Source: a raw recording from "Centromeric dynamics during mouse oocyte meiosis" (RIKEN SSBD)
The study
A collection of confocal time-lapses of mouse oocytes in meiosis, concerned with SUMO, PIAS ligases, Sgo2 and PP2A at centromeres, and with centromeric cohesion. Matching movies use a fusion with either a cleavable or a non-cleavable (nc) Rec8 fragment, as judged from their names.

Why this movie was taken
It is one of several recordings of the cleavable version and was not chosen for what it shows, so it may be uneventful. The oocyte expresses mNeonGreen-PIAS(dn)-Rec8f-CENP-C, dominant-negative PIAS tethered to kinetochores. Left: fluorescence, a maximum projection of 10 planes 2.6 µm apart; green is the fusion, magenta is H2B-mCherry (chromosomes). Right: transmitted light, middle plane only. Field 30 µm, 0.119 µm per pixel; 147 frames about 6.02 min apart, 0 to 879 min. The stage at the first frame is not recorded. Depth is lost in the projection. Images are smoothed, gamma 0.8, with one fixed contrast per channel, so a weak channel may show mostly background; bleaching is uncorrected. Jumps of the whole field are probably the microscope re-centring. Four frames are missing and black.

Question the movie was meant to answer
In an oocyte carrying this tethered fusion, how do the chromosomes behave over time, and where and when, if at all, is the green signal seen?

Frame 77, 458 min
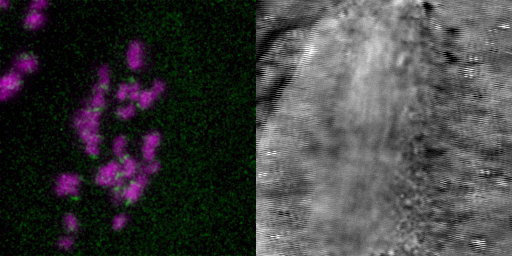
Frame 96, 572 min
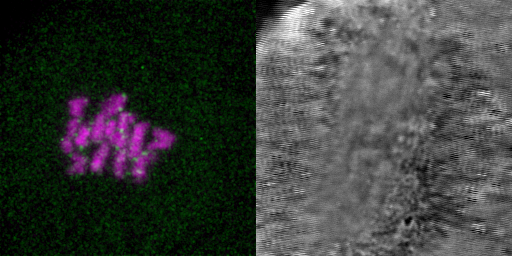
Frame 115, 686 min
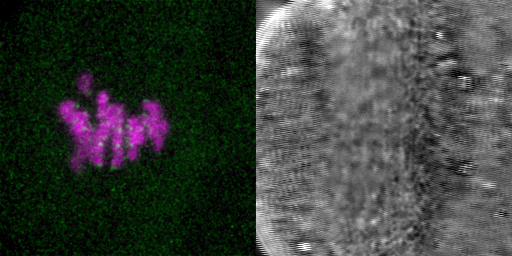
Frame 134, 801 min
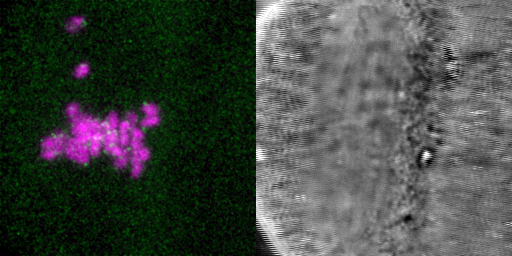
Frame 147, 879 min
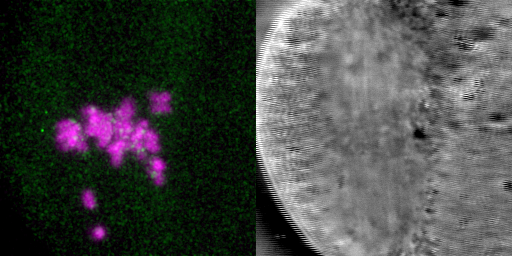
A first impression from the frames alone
Small bodies repeatedly leave and re-approach a metaphase II band that never tightens. Seen: from 578 to 879 min small H2B-marked bodies lie up to about 14 µm from the band, swing back, and appear on either face, with no coordinated anaphase II. The notes put each at roughly 2–4% of the H2B signal, below the 5% of an average sister pair. Established: aligned metaphase II centromeres in mouse oocytes normally stay near the equator. Inference: these could be single chromatids freed by weakened centromeric cohesion, which cannot balance pulling from two poles. Small or misaligned sister pairs and late congression remain possible. Non-cleavable recordings also show outliers, so tether cleavage is not needed.

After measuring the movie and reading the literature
Small chromosome bodies wander a waiting egg's spindle
In one mouse egg waiting at its second division, one or two small chromosome bodies keep leaving and rejoining the central band for five hours; they may be chromosome halves that came apart early, but the images cannot prove it.

The decisive tests, kinetochore counts per body and an untreated filmed egg, cannot be run on these movies, and two substitutes did not discriminate. In sister movie L24 a face-on plate counts as about 20 objects, probably intact pairs, yet 10-12 per frame are as small as the size cut used here, and they average about one green focus each. Neither size nor foci can therefore prove that a body is half a chromosome.

What is seen is clear. A mouse egg at metaphase II should hold its sister pairs on the spindle equator. Here one or two small bodies lie outside the band in 38 of 50 frames over five hours, up to 14.9 µm from its centre, returning to it and sometimes appearing on the other face, mostly on the upper one. No anaphase II follows. The projection could distort size and distance but not invent separate bodies. Two parts of the first reading fail: similar bodies were already free at 440-464 min, and the band is no thicker than in sister movies.

The likeliest reading, about 70%, is that a few sisters parted early. Two bodies of 2.6-2.7% of the H2B signal appear together, though only the smallest mouse pair should be that light, and projection inflates these values. In the non-cleavable egg L6 small bodies occur in 47 of 47 frames, and the object count exceeds twenty in 8 of 11 frames, against 0 of 11 in L29 and 1 of 9 in L24. The same excess could not be shown in L49 itself, so small intact pairs remain possible (about 25%).

Wandering bodies appear in 2 of 3 scorable cleavable eggs (L49 and, late, L24) and not in L29. The cause is untested. Green foci persist at metaphase II, which would fit a tether that is not fully removed, but unaffected L29 keeps them too, and ordinary cohesion loss during filming cannot be excluded.

The behaviour is in print. In Sycp3-null eggs, kinetochore-identified single chromatids oscillated between the poles or stayed in the plate (PMC11442388). The likely source, Ding et al. 2018, concerns centromeric cohesion after anaphase I by its title, but could not be opened. What remains new is one more setting and a longer record of a known motion, with the bodies' identity unproven. Spreads at several times beside untreated eggs would settle it.

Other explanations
1. Small intact sister pairs lost from, or never held on, the plate: about 25%. For: points d-f; at most two bodies at once. Against: two equally small bodies together, and pole-to-pole style travel.
2. Slow congression as the whole story: about 5%. Against: all bodies are within the band at 91-96, then leave for 5 h; L24 loses bodies after a plate has formed.
3. As a cause, illumination, culture age or ordinary arrest-related cohesion loss: about 40%. For: late onset in L24, residual foci equally present in unaffected L29, no untreated control. Against: L29 was filmed identically and is unaffected; L6 is much worse, though n=1 scorable non-cleavable oocyte.
4. Debris, polar-body chromatin or segmentation artefact: under 3%. Polar-body chromosomes are seen at upper left in 75-83 only; results hold at three thresholds.

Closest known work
PMC11442388 (opened), the nearest: in metaphase II oocytes of Sycp3-null mice with EGFP-CENP-C and H2B-mCherry, single chromatids 'either oscillated between the poles or remained stable within the metaphase plate', and in prometaphase II each crossed the equator at least once. Same: cell, stage, markers, motion. Differs: chromatids arise from meiosis I errors, are kinetochore-identified, and are followed for the first 1.5-2 h of metaphase II. Left as new: only the setting (cleavable tethered PIAS(dn)) and about 5 h of excursions, with the bodies' identity unproven.
PMC8629431 (opened in part): univalents moved back and forth between poles while host dyads aligned; different object.
PMC12436617 (opened in part): sisters separate at the meiosis I-II transition without cyclin B1 inhibition of separase; cites Ding 2018.
PMC8013787 (opened in part): cohesin deprotection at meiosis II; no match found on chromatid excursions.
PMC5454377 (abstract only): premature sister separation in meiosis II in aged mice.
PMC8967304 (abstract only): post-ovulatory aging and cohesin protection; bears on rival 3.
PMC6680117 (abstract only): normal metaphase II attachments are stable until anaphase II.

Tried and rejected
Size as proof of single chromatids: rejected, L24's probable intact pairs overlap it. Foci per body as proof: rejected, L24 averages about one focus per probable pair. Object count in L49: run, inconclusive because the band is seen side-on (9-20 objects in plate frames). Residual foci as predictor: rejected, L29 has them too. Looser plate: rejected. Onset at 578 min: rejected. Equal use of both faces: not supported. L35 and L14 dropped as uninformative; early edge objects in L24 discounted as polar body. Watershed counts can merge or split objects; only differences that hold across three settings are used.

